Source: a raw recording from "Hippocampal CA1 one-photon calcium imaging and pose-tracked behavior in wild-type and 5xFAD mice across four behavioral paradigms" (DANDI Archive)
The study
The authors imaged dorsal CA1 in freely moving wild-type and 5xFAD (Alzheimer's model) mice in open fields and a contextual fear task, some after saline or the NMDA-receptor blocker MK-801, to ask how cells represent place, movement, objects and context.

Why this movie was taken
It is one of many sessions, not chosen for its content. Mouse F07, a 12-month-old 5xFAD male, explores a round 98 cm arena on day 3 of 3, one day after saline; no injection today. GCaMP6s brightens as calcium rises in active neurons, seen by a head-mounted miniscope through a GRIN lens. Left: fluorescence, fixed contrast. Right: local rise above each pixel's 30th percentile, diffuse background removed, black 0 to white +17.9%; field-wide changes show only on the left. 178 frames, each averaging 10 (about 0.34 s), 0 to 59.43 s, starting 535 s into the session; 2.41 µm per pixel. Motion-corrected by the authors; lossy compression leaves blocky texture. Mean speed was 9-13 cm/s at about 8-16 s, otherwise 6 cm/s or less; rearing scored 4.6-5.1 s; mostly by the wall until 28.8 s, then middle zone, centre from 58.3 s. The behaviour video is not shown.

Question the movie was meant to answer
Which cells show calcium rises, when and where in the field, and does activity vary with movement or arena position?

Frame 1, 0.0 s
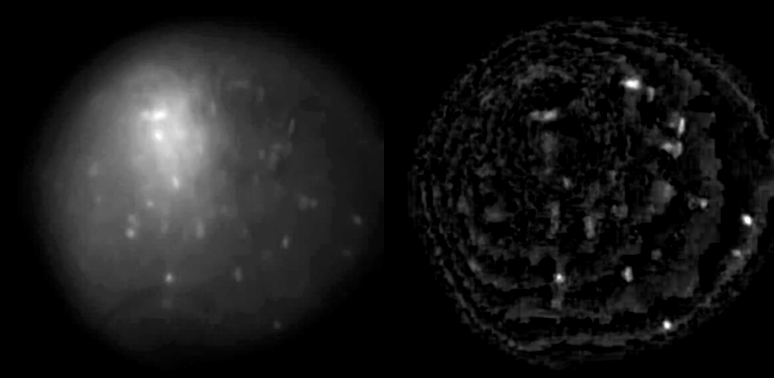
This is the pyramidal cell layer of dorsal CA1 in an awake, walking mouse, viewed through a GRIN lens. CA1 pyramidal neurons combine input from CA3 and entorhinal cortex, and many fire mainly in particular places, so at any moment only a small, changing subset is active while local interneurons restrain the rest. Spikes open voltage-gated calcium channels, and GCaMP6s reports the calcium rise; because it decays over about a second or more, each glow summarises recent bursts rather than single spikes. The CAG promoter driving GCaMP6s is not specific to pyramidal cells, so most active somata are probably pyramidal but some could be interneurons. In 5xFAD mice, amyloid is heavy in CA1 at 12 months [PMC11594373], and slice work reports hyperactive CA1 pyramidal neurons [PMC8204558], but one animal without a control cannot show that here. The recording asks whether different cells become active as this mouse moves between wall and centre and changes speed.

At the start, the mouse is slow and near the wall, and activity is sparse: roughly a dozen soma-sized spots stand above their own baselines, the strongest scattered widely, including two near the lens rim, rather than clustered. They are probably somata whose calcium rose before or as the clip began. The broad glow mostly disappears once baseline and diffuse background are removed, so it is mainly steady light from out-of-focus or densely labelled tissue; steady firing there would be removed too.

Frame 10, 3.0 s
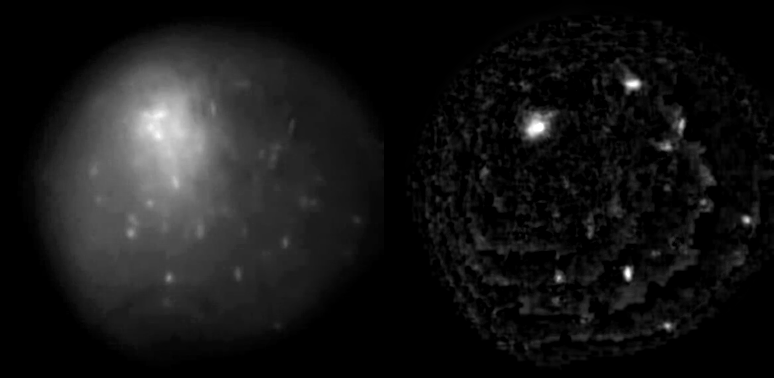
One CA1 neuron, or possibly a tight overlapping pair, probably fires a strong burst of spikes inside the densely glowing region. Its calcium is only faintly raised at 0.7 s, climbs steeply by 1.0 s, is brightest from about 1.3 s and remains high at 3.0 s with slight fading. Such a fast rise and slow fall fits calcium entering during a burst, followed by slow clearance and GCaMP6s unbinding. The display clips at white, so further spiking during the plateau can't be excluded. The soft halo is probably scattered light, perhaps with dendrites or neighbours. The earlier note's background glow therefore also hides at least one active cell.

Elsewhere, an elongated soma in the lower field strengthens and stays active, while several weak central cells and the cell at the lateral rim dim, consistent with decay of earlier transients. Activity is changing hands cell by cell while the mouse moves slowly near the wall; one event can't show whether place, movement or chance drove it.

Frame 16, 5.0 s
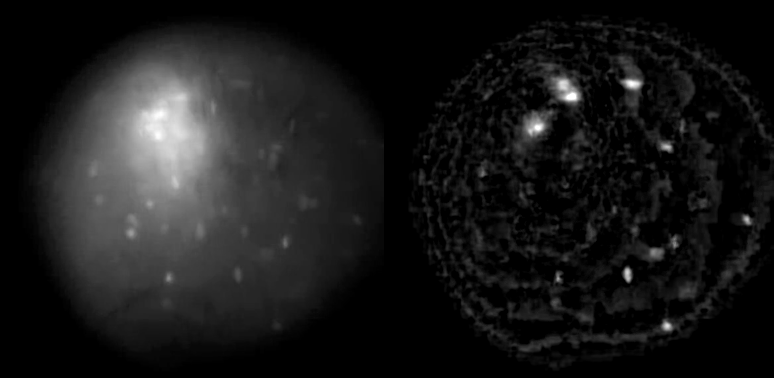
Two neighbouring CA1 neurons probably begin firing together as the mouse rears. Near the upper edge of the densely glowing region, little stands out at 4.4 s; a diffuse rise appears at 4.7 s and resolves by 5.0 s into two adjacent peaks, the lower one stronger. Two active somata are the likeliest source, though one cell and its dendrite could look similar. The rise overlaps the scored rear (4.6-5.1 s), but also a half-second step away from the wall into the middle zone (4.4-5.0 s), so posture, head direction, changed sensory input or position might be driving them. The diffuse fluorescence of the whole field climbs too, by about 13% between 4.0 and 5.0 s, as summed activity in neuropil and out-of-focus cells could do, or a small change of focus or blood volume. The neighbouring active cells hold steady and the pair stands above the local background, which favours real calcium entry in these cells.

The cell that burst around 1 s fades gradually across these two seconds, as expected if firing has slowed and calcium is being cleared. The lower elongated soma remains active. Rim spots dim and return along with the edge background, so those fluctuations are weak evidence of new firing.

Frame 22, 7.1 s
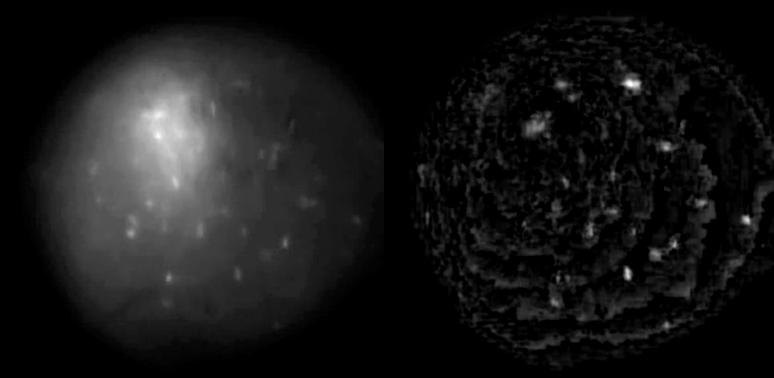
The paired neurons have probably stopped or sharply slowed their firing soon after the rear ended, and their calcium is now being cleared. Both stay bright until about 5.4 s, then fade steadily and are barely raised by 7.1 s. The lower peak, initially stronger, falls faster until the two match, which favours two separate sources over one cell and its dendrite. The short response fits a rear-linked input, but a brief burst of any cause would look similar.

The field's diffuse fluorescence follows a similar course: it is about 18% above its 4.0 s level from 5.4 to 6.0 s and has lost most of that by 7.1 s. The pair may therefore belong to a broader, brief rise in CA1 activity around the rear, although movement-linked focus or blood changes could produce the diffuse part. A neighbouring soma toward the upper centre stays bright throughout, so the pair's fading is not merely this background falling.

The neuron that burst near 1 s dims more slowly and is still raised six seconds later. It probably kept firing at a lower rate, though a larger calcium load or overlapping cells could also prolong the signal. From about 6.4 s, several small central somata become slightly clearer. Because the background around them shifts as well, weak recruitment there is only possible.

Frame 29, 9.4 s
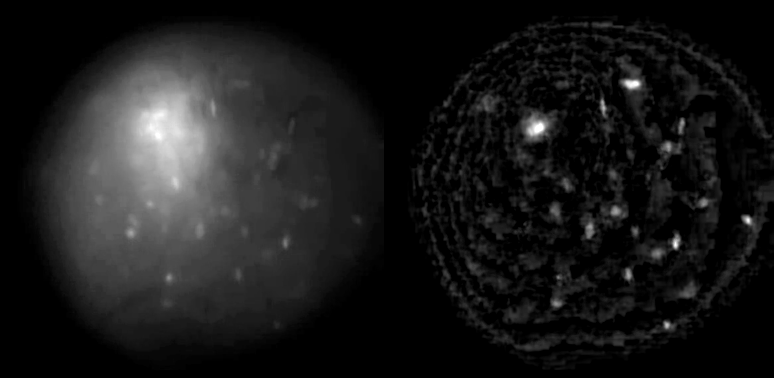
The neuron in the densely glowing region, or a tightly overlapping neighbour, probably fires a second burst as the mouse speeds up. Its calcium declines until 8.1 s, still slightly raised from the burst near 1 s, then jumps by 8.7 s to a compact, clipped peak that only begins to fade by 9.4 s. The rise coincides with the start of faster movement at about 8 s, but this neuron also burst while the mouse was slow, so speed alone is a poor explanation; a place or other input could be driving it.

The field as a whole brightens with the run: its diffuse fluorescence is about 8% higher by 9.1 s than at 7.1 s. Summed neuropil and out-of-focus activity could produce this, as could movement-linked focus or blood changes. Sharp somata do not simply follow it. A central soma and one in the lower lateral field strengthen, while the elongated lower soma weakens and the rear-linked pair is close to baseline.

A narrow streak also emerges, from about 8.1 s, while a second one, bright at the start of the clip, brightens again. They could be dendrites or obliquely viewed somata. The first streak brightens without matching darkening on either side, which argues against sideways tissue movement, though not against a change of focus.

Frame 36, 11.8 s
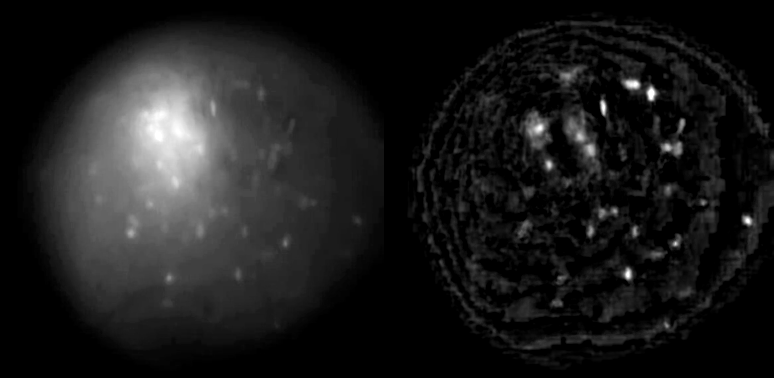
At least three or four further CA1 neurons probably begin firing as the mouse runs, at staggered times. One beside the steadily bright upper-central soma is absent at 10.1 s, faint at 10.7 s and near white by 11.4-11.8 s, as expected when spikes keep adding calcium faster than it is cleared. Inside the dense glow, a compact soma below the earlier bursting neuron appears by 11.1 s, peaks at 11.4 s and is already fading, suggesting a shorter burst. Across from it, a diffuse rise from about 10.1-10.7 s resolves into two adjacent peaks, probably two somata blurred by scatter. The dark gap between these groups is probably an effect of background removal, not inhibition.

The earlier burster fades slowly, and several central somata dim. Even so, more compact active spots are visible now than at any earlier time in the clip, and the field's diffuse fluorescence is at its highest, so the run comes with a general rise in activity as well as turnover between cells. The mouse also leaves the wall for the middle zone at 11.3 s, so successive place fields could be driving the recruits, but several begin before that crossing, and without the path, speed or chance remain possible. One narrow streak persists and brightens in place, making brief tissue movement less likely, though sustained focus drift could still explain it.

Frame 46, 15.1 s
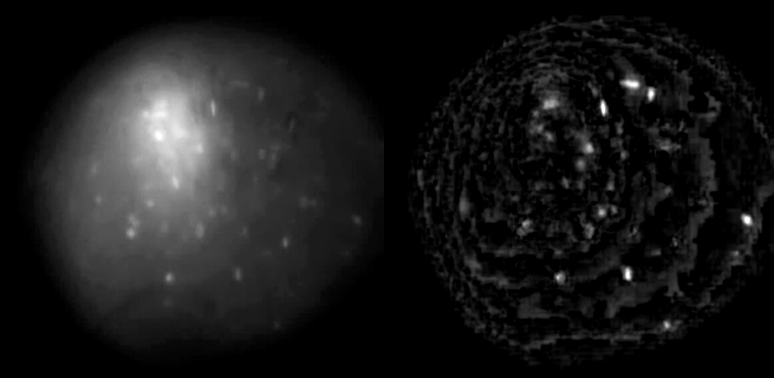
Most of the CA1 neurons that became active early in the run have probably stopped or slowed their firing. Their declines begin while the mouse is still running and still in the middle zone, which it leaves for the wall at 14.7 s, so neither running nor being in that zone is enough to hold them active. The repeat burster and the compact soma below it fade between 11.8 and 14.1 s. Several lateral somata follow, the lower one staying bright until about 13.4 s and almost gone by 15.1 s. These staggered declines fit separate bursts ending and calcium being cleared cell by cell.

Fewer cells take over. A lower-field soma strengthens from about 12.8 s and mostly stays raised. Beside the fading pair in the dense glow, a source just below gains prominence from 12.8 s and fluctuates, and a diffuse spot near the glow's upper edge appears only at 15.1 s, too late to judge.

The upper-central somata, elongated lower soma, rim cell and bright streak persist, one upper-central soma weakening. They may be firing repeatedly, but a focus shift sustained by running could contribute, especially to the streak.

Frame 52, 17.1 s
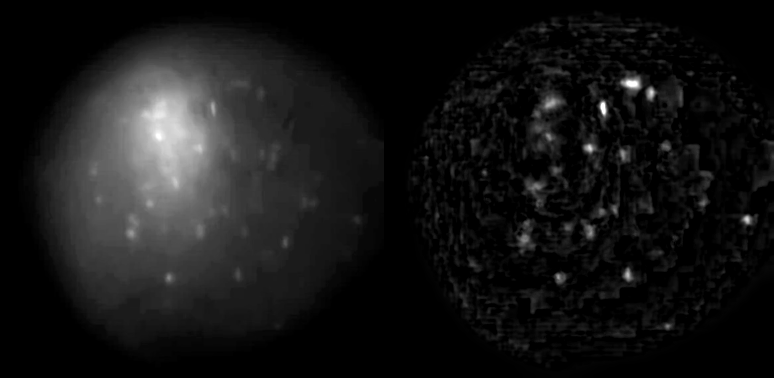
CA1 activity winds down broadly as the run ends at about 16 s, while its active cells keep changing. The field's diffuse fluorescence drops by roughly a tenth between 13.8 and 16.1 s, mirroring its rise during the run, as less summed neuropil and out-of-focus firing would do, though movement-linked focus or blood changes could contribute. In sharp somata the decline is staggered. The elongated lower soma dims gradually, a central soma fades from 15.1 to about 16.5 s, and of two adjacent sources in the dense glow, the lower is nearly gone by 16.1 s while the upper stays raised. These look more like individual bursts ending than one shared switch.

Weak recruitment accompanies them. The diffuse spot at the glow's upper edge persists throughout, so the rise first seen at 15.1 s is probably real, perhaps from a deeper or out-of-focus neuron. A faint patch in the lower glow appears around 16.1 s and remains, but other spots that sharpen only at 17.1 s, during a brief step into the middle zone (16.5-17.1 s), coincide with a background change.

The upper-central somata and narrow streak stay bright after slowing. That weakens a focus shift tied to running as their explanation, though a lasting shift or slow calcium clearance remains possible.

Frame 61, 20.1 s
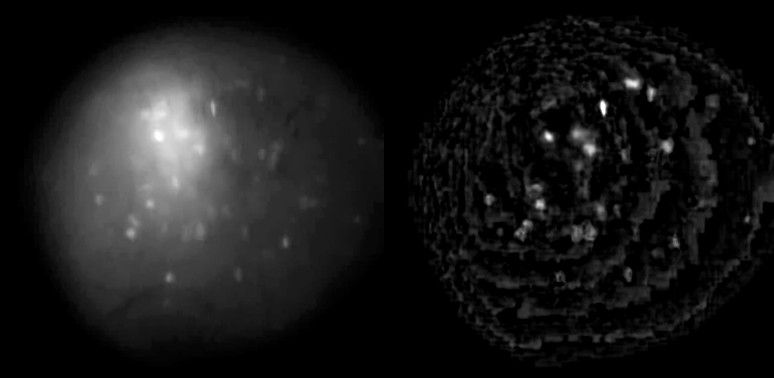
CA1 recruits a few different neurons while the mouse moves slowly near the wall, showing that turnover of active cells doesn't need running. A compact soma in the dense glow is weak until 18.1 s, then climbs through 19.1 s and is bright by 20.1 s. Another, at the glow's lower border, strengthens by 18.8 s and stays up, as does a central soma on the far side of the streak. Such gradual rises suggest repeated spiking that adds calcium faster than it is cleared, rather than one strong burst.

Meanwhile the diffuse source at the glow's upper edge and two lower-field somata fade, mostly by 18.8 s, and the rim cell weakens, probably as their firing slows.

The field's diffuse fluorescence reaches a low at 18.8 s and then climbs about 18% by 20.1 s, much like the rise around the rear, so a broader increase in CA1 activity or a change of focus may be starting. At 20.1 s a diffuse rise also appears beside a still-active soma in the glow, perhaps an out-of-focus neuron starting to fire; with the whole field brightening in that frame, it needs confirmation. A spot seen only at 18.1 s vanishes by 18.8 s, unusually fast for GCaMP6s, so it is doubtful evidence of a burst.

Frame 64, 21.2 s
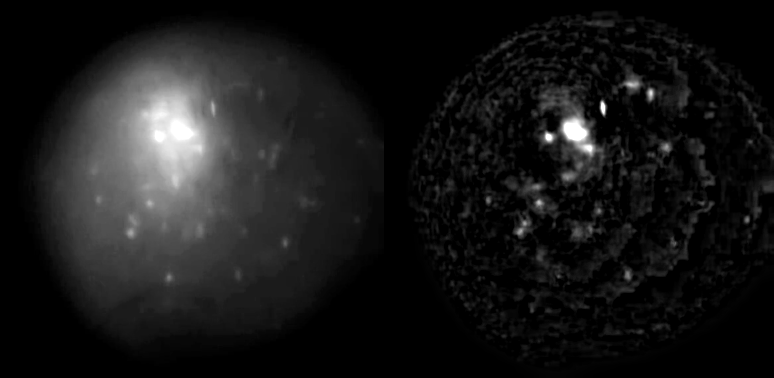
A CA1 neuron in the dense glow, probably joined by a close neighbour, fires a strong burst near the wall as the mouse picks up a little speed, from about 2 to 6 cm/s on average. The diffuse rise left doubtful at 20.1 s is now confirmed: it clips at white by 20.5 s, stays there through 20.8 s and broadens by 21.2 s. Rapid calcium entry through voltage-gated channels during repeated spiking would explain this. The late broadening to one side could be a second soma starting to fire, but scatter from a brighter cell clipping over a larger area would look similar. The soma just below also brightens, perhaps partly from that scattered light, while the compact soma on the other side holds steady, so the tissue has not simply shifted focus.

The burst comes while the field's diffuse fluorescence is still high after its climb before 20.1 s, so it may be the sharpest part of a wider, movement-linked rise in activity. Beyond the glow, the central soma past the streak and several lower central somata nevertheless weaken. Slower firing would fit, but the background changes too, and local inhibition cannot be inferred. There is no fast run or scored rear, so this burst's trigger remains unknown.

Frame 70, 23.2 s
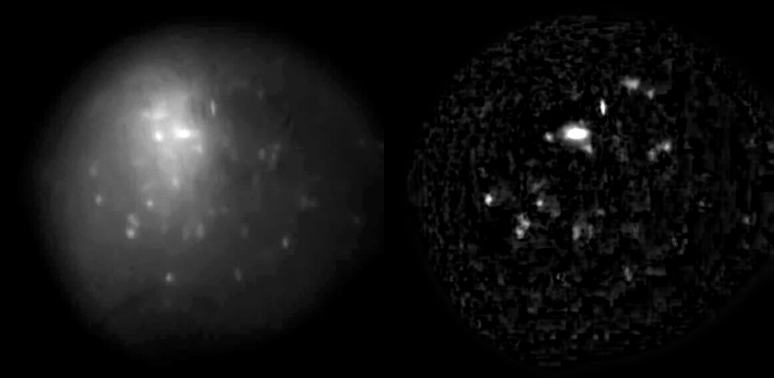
The strong burst in the dense glow probably ends in stages, as one of two overlapping neurons slows its firing before the other. Their combined bright area is largest around 21.5 s, then loses its upper part by 22.5 s, leaving a shorter, sideways-elongated source that still clips at 23.2 s. A single fading cell should shrink around a fixed centre, so this uneven retreat favours the second soma suspected at 21.2 s, though a cell plus its dendrite remains possible. The soma just below dims in step with them, consistent with part of its earlier rise being scattered light; the compact soma alongside fades more gradually.

Other CA1 cells follow separate courses while the mouse stays slow near the wall. The central soma past the streak recovers by 21.8-22.2 s, then dims as a weak neighbour emerges. A lateral soma strengthens from about 22.5 s and is bright by 23.2 s, while the overall glow falls, so new spiking there is likely.

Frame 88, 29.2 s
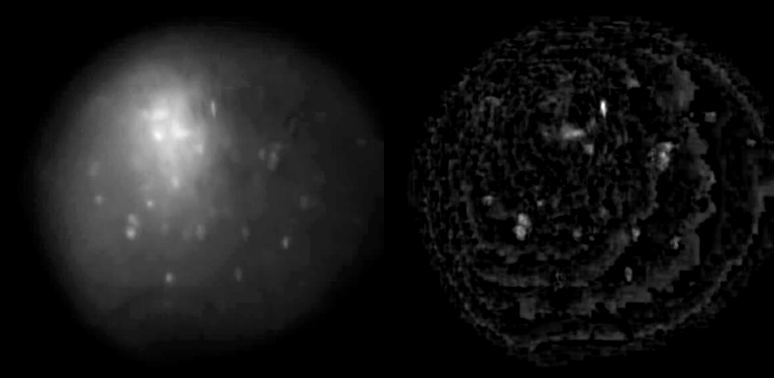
CA1 activity becomes sparser as the mouse stays slow near the wall: most recently active neurons have probably slowed their firing, with few replacements. The burst in the dense glow still clips at 24.2 s, then shrinks and dims to a faint, sideways-elongated residue by 28.2-29.2 s. Slow calcium clearance and GCaMP6s unbinding fit this gradual fall, though low-rate firing could prolong it. The compact soma alongside fades sooner, the lateral soma that rose near 23 s is weak by 26.2 s, and the upper-central somata dwindle, so this is a staggered decline.

One lower central soma runs against the trend, becoming compact and clear from 25.2 to 27.2 s before fading. At 29.2 s, just after the mouse re-enters the middle zone at 28.8 s, the central cluster past the streak and the lower lateral somata look stronger, but the diffuse field brightens too, so recruitment by the new location is unproven.

The streak still clips on the display, but in raw fluorescence it is only slightly below the maximum it reached between about 16 and 20 s. A rise and fall spread over tens of seconds is far slower than a single GCaMP6s transient, so either firing continues or a slow focus change is involved; the recording cannot separate them.

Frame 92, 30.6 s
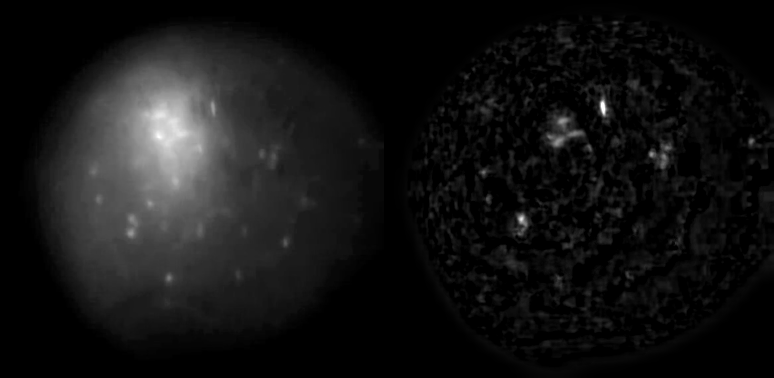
A small group of CA1 neurons in the dense glow probably fires briefly, about a second after the mouse enters the middle zone. Beside the fading residue of the last burst, a spot and a diffuse rise appear by 29.5 s; by 29.9 s they become a curved band with a separate peak above it, dimming slightly by 30.6 s. The new signal lies to one side of the residue, so it is more than slow decay. The peak above suggests at least one additional soma, while the band could be neighbouring somata blurred together or a soma with a dendrite. A slight local tissue shift could also draw such a curve, although the streak holds its place. The timing would suit a place input, but three briefer visits to the same zone, from 4.4, 11.3 and 16.5 s, raised these sources little or not at all, so the zone as such is a poor cue; a particular spot within it remains possible.

Several lower central and lateral somata fade with the edge background, so their apparent strengthening at 29.2 s was probably not recruitment. In the lower lateral pair, the upper soma stays bright while its partner dims, consistent with separate firing.

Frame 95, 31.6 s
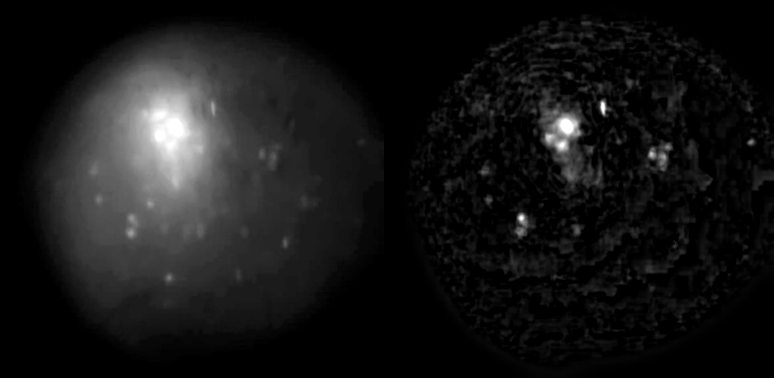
CA1 neurons in the dense glow escalate to a strong, clustered burst about 2.5 s after the mouse enters the middle zone. The separate upper peak strengthens slightly at 30.9 s, broadens by 31.2 s and becomes a compact, clipped soma by 31.6 s, an acceleration that fits rapid calcium entry as spiking intensifies. The curved band below breaks up while two smaller peaks sharpen at 31.6 s, favouring several somata over one cell and its dendrite. The earlier "brief" firing was therefore probably the start of this larger event.

A diffuse rise also spreads below the cluster, mainly to one side. Scatter from the bright soma should be more even, so out-of-focus neurons or active neuropil probably contribute.

The central trio past the streak holds steady and the lower lateral pair changes little, so recruitment is local. The mouse is moving at only about 1 cm/s, so faster movement is not needed for a strong burst. Its exact position could drive the cells, but they did not respond comparably on the three earlier, shorter visits to this zone.

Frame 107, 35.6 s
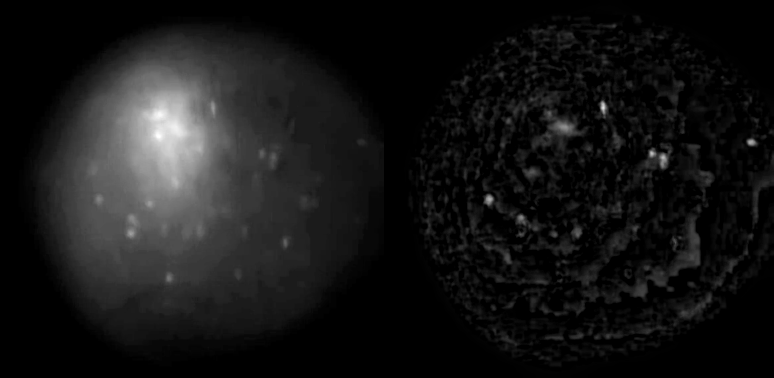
The clustered CA1 burst peaks and ends while the mouse stays in the middle zone, so being in that zone is not enough to keep these neurons firing. At 32.2 s the main soma still clips and a further peak joins on its lower inner side, probably a late-recruited neighbour. The smaller peaks then fade almost entirely by about 34 s, while the main soma dims more slowly, as expected if spiking slows and larger calcium loads take longer to clear. By 35.6 s only a faint, sideways-elongated residue remains, much like the one before this burst, so some of those cells may have kept firing weakly throughout.

The diffuse rise below the cluster largely vanishes between 32.2 and 32.9 s, unusually fast for GCaMP6s, so a background or focus change now seems likelier than out-of-focus firing.

Elsewhere, one lateral soma strengthens gradually as the nearby lower pair weakens, and two of the central trio stay bright. A second rim cell, higher along the same edge than the one active early in the clip, also brightens, but edge background makes that less certain.

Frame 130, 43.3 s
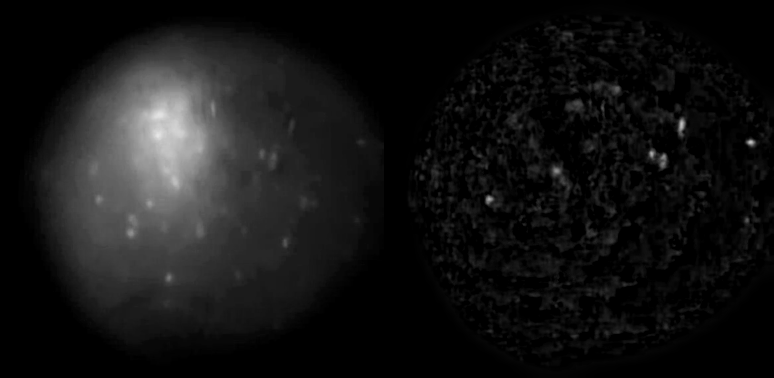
CA1 activity stays sparse in the middle zone, with small handovers between neurons instead of another clustered burst. The residue of that burst is gone by 36.9 s, when a diffuse source appears lower in the dense glow. As it weakens, a compact soma beside it is bright by 38.3 s, remains raised through 42.0 s and is fading at 43.3 s. Repeated spiking probably prolongs its calcium signal, since one short burst would normally clear sooner. Brief patches nearby at 40.6 and 42.0 s are too transient to count as firing.

Elsewhere, the upper soma of the lower lateral pair and a lower central soma fade by about 40 s, while the central pair and the second rim cell persist, so this is not a uniform decline. A little faster walking near 42-44 s brings no clear rise in the field's diffuse fluorescence, so that signal does not follow every change of speed.

The long-bright streak continues the slow dimming it began well before this interval, as a similar streak past it strengthens from about 40 s. Whatever raised the first streak was therefore not permanent. The field stays registered to within about half a micrometre, so a sideways tissue shift is an unlikely cause of the exchange; a slow focus change or separate neurons changing their firing could explain it.

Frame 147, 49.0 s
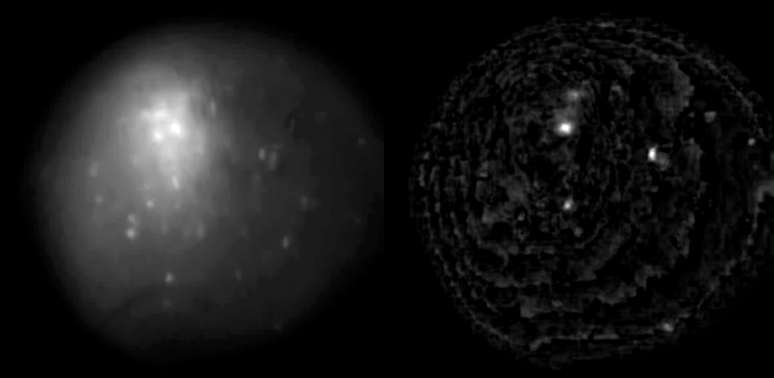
CA1 activity picks up again while the mouse moves slowly in the middle zone, as neurons in and just below the dense glow begin firing in a staggered sequence. A neighbour joins the lower compact soma at 44.3 s, so that group was not simply fading out at 43.3 s; it disperses into small peaks and is nearly gone by 47.0 s. Meanwhile, a diffuse rise higher in the glow at 45.3 s gives way to a distinct soma, which fluctuates before becoming brightest at 49.0 s, probably as its spiking intensifies. Another above it peaks near 47.0 s, then fades.

A soma below the glow, not evident at 47.0 s, is near white at 48.0 s and clearly dimmer by 49.0 s, fitting one short burst and early calcium clearance. In the central pair, one cell strengthens from about 46 s while its partner stays weak, so they fire separately. The lateral soma, rim cell and second streak fade. No zone change or run accompanies this recruitment, though place within the zone could still contribute.

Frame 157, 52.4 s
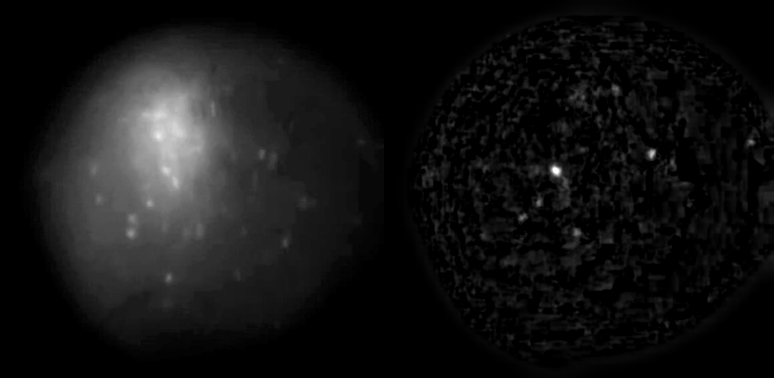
One CA1 neuron low in the dense glow fires a strong burst while the mouse is still slow in the middle zone, and it is probably the same compact soma that was raised from about 38 to 45 s, since the two occupy the same place to within about a micrometre. The soma is not evident at 51.4 s, is near white by 51.7 s and is still compact and bright at 52.4 s, as expected when rapid spiking lets calcium in faster than it can be cleared. Reactivating after about six quiet seconds without a change of zone fits a cell driven by a finer cue than zone or running. A curved tail runs from it at 51.7 s and fades while the soma stays bright. This could be a dendrite, but it points to a neighbour that is always visible in raw fluorescence, so weak activity there is also possible.

The previous group winds down first. The soma brightest at 49.0 s dims sharply by 49.7 s, revealing a weaker neighbour, and both fade by 51.4 s. That first drop is fast for GCaMP6s, so focus or background probably contributes. The soma below the glow nearly disappears by 50.0 s, supporting one short burst.

A weak source beside the fading pair lasts from 50.7 to 51.7 s. The active cell of the central pair stays raised, dimming only late, so its firing follows a separate course.

